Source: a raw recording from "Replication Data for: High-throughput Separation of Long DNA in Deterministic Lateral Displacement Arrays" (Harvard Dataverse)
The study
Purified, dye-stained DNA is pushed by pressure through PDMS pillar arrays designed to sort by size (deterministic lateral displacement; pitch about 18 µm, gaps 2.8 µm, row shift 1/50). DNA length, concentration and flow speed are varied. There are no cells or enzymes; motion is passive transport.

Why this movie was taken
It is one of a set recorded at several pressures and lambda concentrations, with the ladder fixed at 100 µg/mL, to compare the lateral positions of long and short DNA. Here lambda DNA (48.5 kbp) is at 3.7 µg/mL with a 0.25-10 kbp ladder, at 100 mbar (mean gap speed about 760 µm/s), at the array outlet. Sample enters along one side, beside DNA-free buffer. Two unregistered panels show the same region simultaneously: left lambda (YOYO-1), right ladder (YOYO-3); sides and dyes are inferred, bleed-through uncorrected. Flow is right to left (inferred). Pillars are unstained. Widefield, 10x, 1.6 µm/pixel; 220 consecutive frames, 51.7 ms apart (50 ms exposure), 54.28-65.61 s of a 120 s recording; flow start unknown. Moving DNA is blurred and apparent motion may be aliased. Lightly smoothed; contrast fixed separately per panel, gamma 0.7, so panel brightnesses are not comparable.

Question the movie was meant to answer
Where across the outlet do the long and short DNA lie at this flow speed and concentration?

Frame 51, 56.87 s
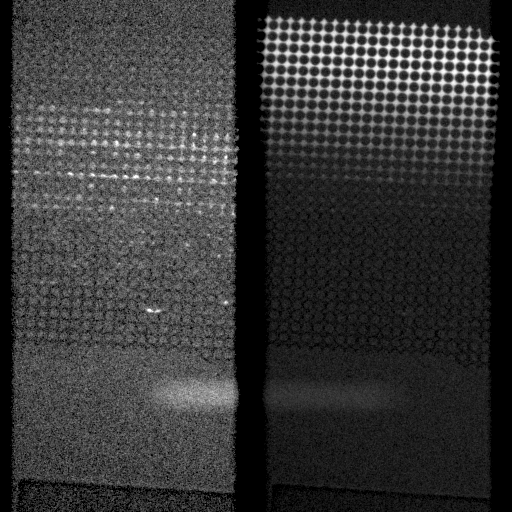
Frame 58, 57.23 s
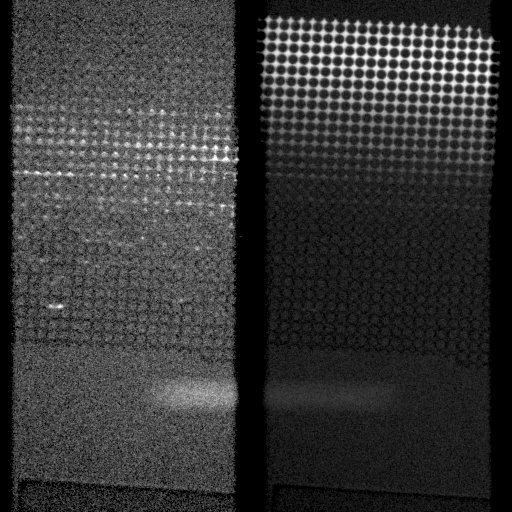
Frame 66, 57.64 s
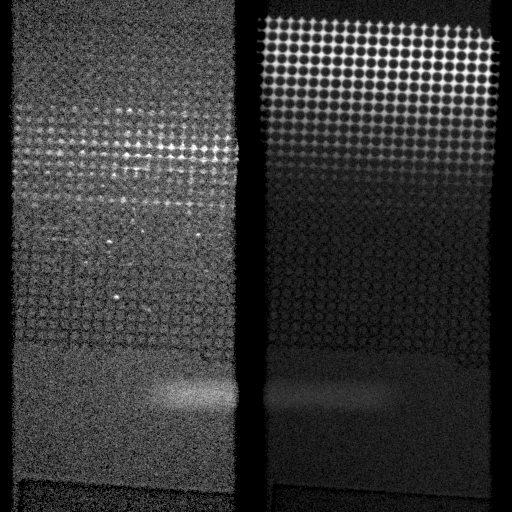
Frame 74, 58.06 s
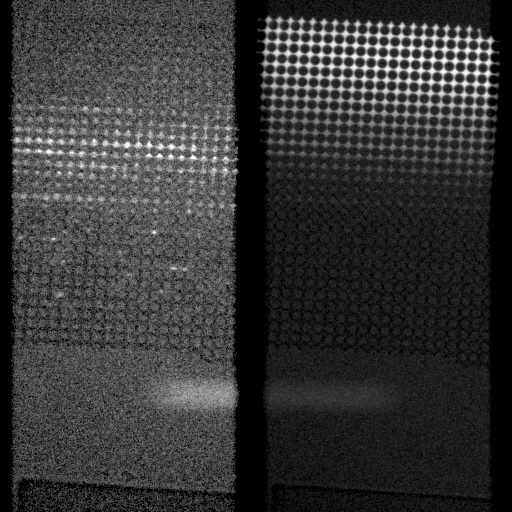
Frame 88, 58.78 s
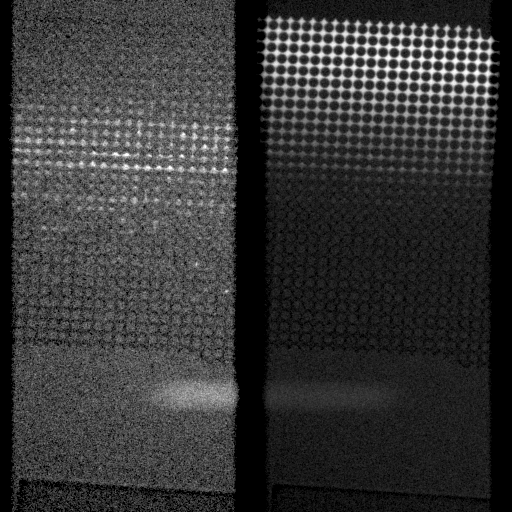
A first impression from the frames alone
DNA appears to speed up along the view toward the outlet. Seen in the speed estimates: when one object's speed changed during passage, the change reported was nearly always an increase downstream (360 to 430, 190 to 250, 180 to 250, 300 to 430, 230 to 360 and 500 to 590 µm/s). In the band, fresh upstream fronts often move at about 150-300 µm/s while loads draining downstream move at 330-500 µm/s, and one pulse sped up from 250-300 to 300-400 µm/s between 57.2 and 58.1 s. Random changes in conformation, depth or pillar contact should give slowing as often as speeding up. Inference: a real flow gradient near the outlet, progressively shorter dwelling at pillars, or coils gradually stretching. The sample is small, uses approximate speeds and was not selected blind; faint fronts may also look too slow.

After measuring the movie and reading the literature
Bright DNA speeds up; some faint DNA slows
Near the outlet of a pillar sorting device, 13 of 19 clearly tracked bright DNA objects moved more than 10% faster in the downstream half of the view and none slowed by that much, but several fainter, faster objects visibly slowed down, and the cause is not established.

Long DNA in this device is displaced by riding along pillar edges, where fluid is slow. The first reader saw DNA speeding up downstream in the outlet view and inferred a flow gradient, shorter dwelling or stretching.

Two needed tests are missing or unfavourable. No beads or mid-array view exist to give solvent speed, and lateral position measured at the pillar constrictions, though poorly resolved, shows no relation to speed. The cause therefore stays open.

What is seen: I straightened each pillar row into a kymograph and traced objects without favouring a direction. Nineteen tracks in the main movie stand clear of a shuffled control. Thirteen of 19 gain more than 10%, six of 19 stay within 10%, none slows by more than 10%; the median gain is 27%. It is not universal: five fainter, faster objects visibly slow in rows 264, 286 and 297, and over all 51 traced paths, many of them weak, 24 rise and 18 fall. Conspicuous objects thus represent one part of the population.

Row averages also rise downstream: 13% at 230 ug/mL and 100 mbar (18 of 27 rows up by more than 10%, none clearly down), 12% at 10 mbar (7 of 12), and 12% in the main movie, where it is not significant (8 of 16 up, 3 down, p=0.13). Synthetic constant-speed rows return no gain, and pillar pitch is even.

What is inferred: speed may depend on distance from the pillar. In the wide pores, offset and speed correlate strongly (0.87, 38 half-tracks), and DNA lies slightly further from the upper pillar downstream in 17 of 19 objects and in nearly every row of two other movies. This would let both signs of speed change occur in one row, which a solvent gradient alone would not. But objects that shift more do not measurably accelerate more (p=0.085 to 0.86), slow DNA dwelling in pores could create the offset, and a fixed optical offset could create the common shift. I give this explanation about 50%.

Could processing have made it? Each exposure averages 50 ms, which blurs length and lateral position, so neither stretching nor lane shift is secure. The 11 s excerpt limits the count. Two-dimensional projection hides height in the channel, so a change in depth is untested. None of these should create a one-sided speed change in secure tracks, which rests on arrival times.

The source, in the passages read, gives one flow speed per run and lateral profiles. The nearest opened work is theory linking particle speed to the nonuniform flow in slanted arrays (PMC12177873). New here is only the measured speed change near the outlet. Tracking beads at the outlet and mid-array would decide.

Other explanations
Solvent acceleration alone. For: row averages rise 12-13% in three recordings, though not significantly in the main one. Against: secure objects range 0.95-2.0; five named faint objects slow in the same rows. About 20% as sole cause.

Gradual stretching. For: apparent length rises 2.3 to 3.7 px downstream (p=0.007). Against: 50 ms blur lengthens faster objects by itself; it does not predict slowing. Not separable at 10x. About 10%.

Shorter dwelling at pillars. For: multi-frame stops upstream and few downstream in rows 252 and 264. Against: row 297 shows long dwells downstream and long dwells are too few to map. This restates the speed change rather than causing it. About 10%.

Light damage or bleaching. Against: brightness of secure objects does not fall (1.08, p=0.07); the 10 mbar movie, with longer exposure in view, is no stronger (1.12). About 5%.

Artefact. Synthetic controls and direction-neutral tracing argue against it for speed; the null leans slightly to slowing (13 down, 8 up at z>1.8). Pillar pitch is equal in the two halves to about 0.2%. Under 5% for the speed change of secure tracks; substantially higher for the lateral offsets.

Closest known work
Nearest: PMC12177873 (opened by passages): theory of hydrodynamic chromatography in slanted pillar arrays; particles of different size travel at different average speed in a nonuniform velocity profile. Same principle (speed depends on the lanes explored); differs in being rigid-sphere theory averaged over the lattice. Left as new: a measured speed change of single long-DNA objects within about 20 columns near the outlet, cause unknown.
PMC9611613 (source; opened in parts): same device and DNA; lateral positions and conformations, not speed along the array.
PMC10893274 (opened by passages): concentrated DNA waves in pillar arrays, regions of low and high speed; no downstream acceleration of single objects in the passages read.
PMC10603618 (opened by passages): DNA waves and pillar symmetry; says trajectory measurements are still needed.
PMC11506467 (opened by passages): side walls disturb DLD streamlines; cells, not speed near the outlet.

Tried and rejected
- Six-column block lags: low correlations, some negative lags; replaced by three-column lags.
- Lattice slope limited by Fourier binning; replaced by a pillar fit, rms about 0.1 px. A check crashed and was rerun.
- Low-z automatic tracks rejected for counts; hence the pooled offset correlations over all 40 tracks and the median shift of faint tracks are only supporting.
- Ladder panel as solvent control: its row speeds nearly copy the lambda panel, so not independent.
- Fixed spatial dwell zone: too few events.
- Pitch gradient rejected.
- Lane position at constrictions: no relation to speed; the lane explanation was lowered from 75% to 50%.

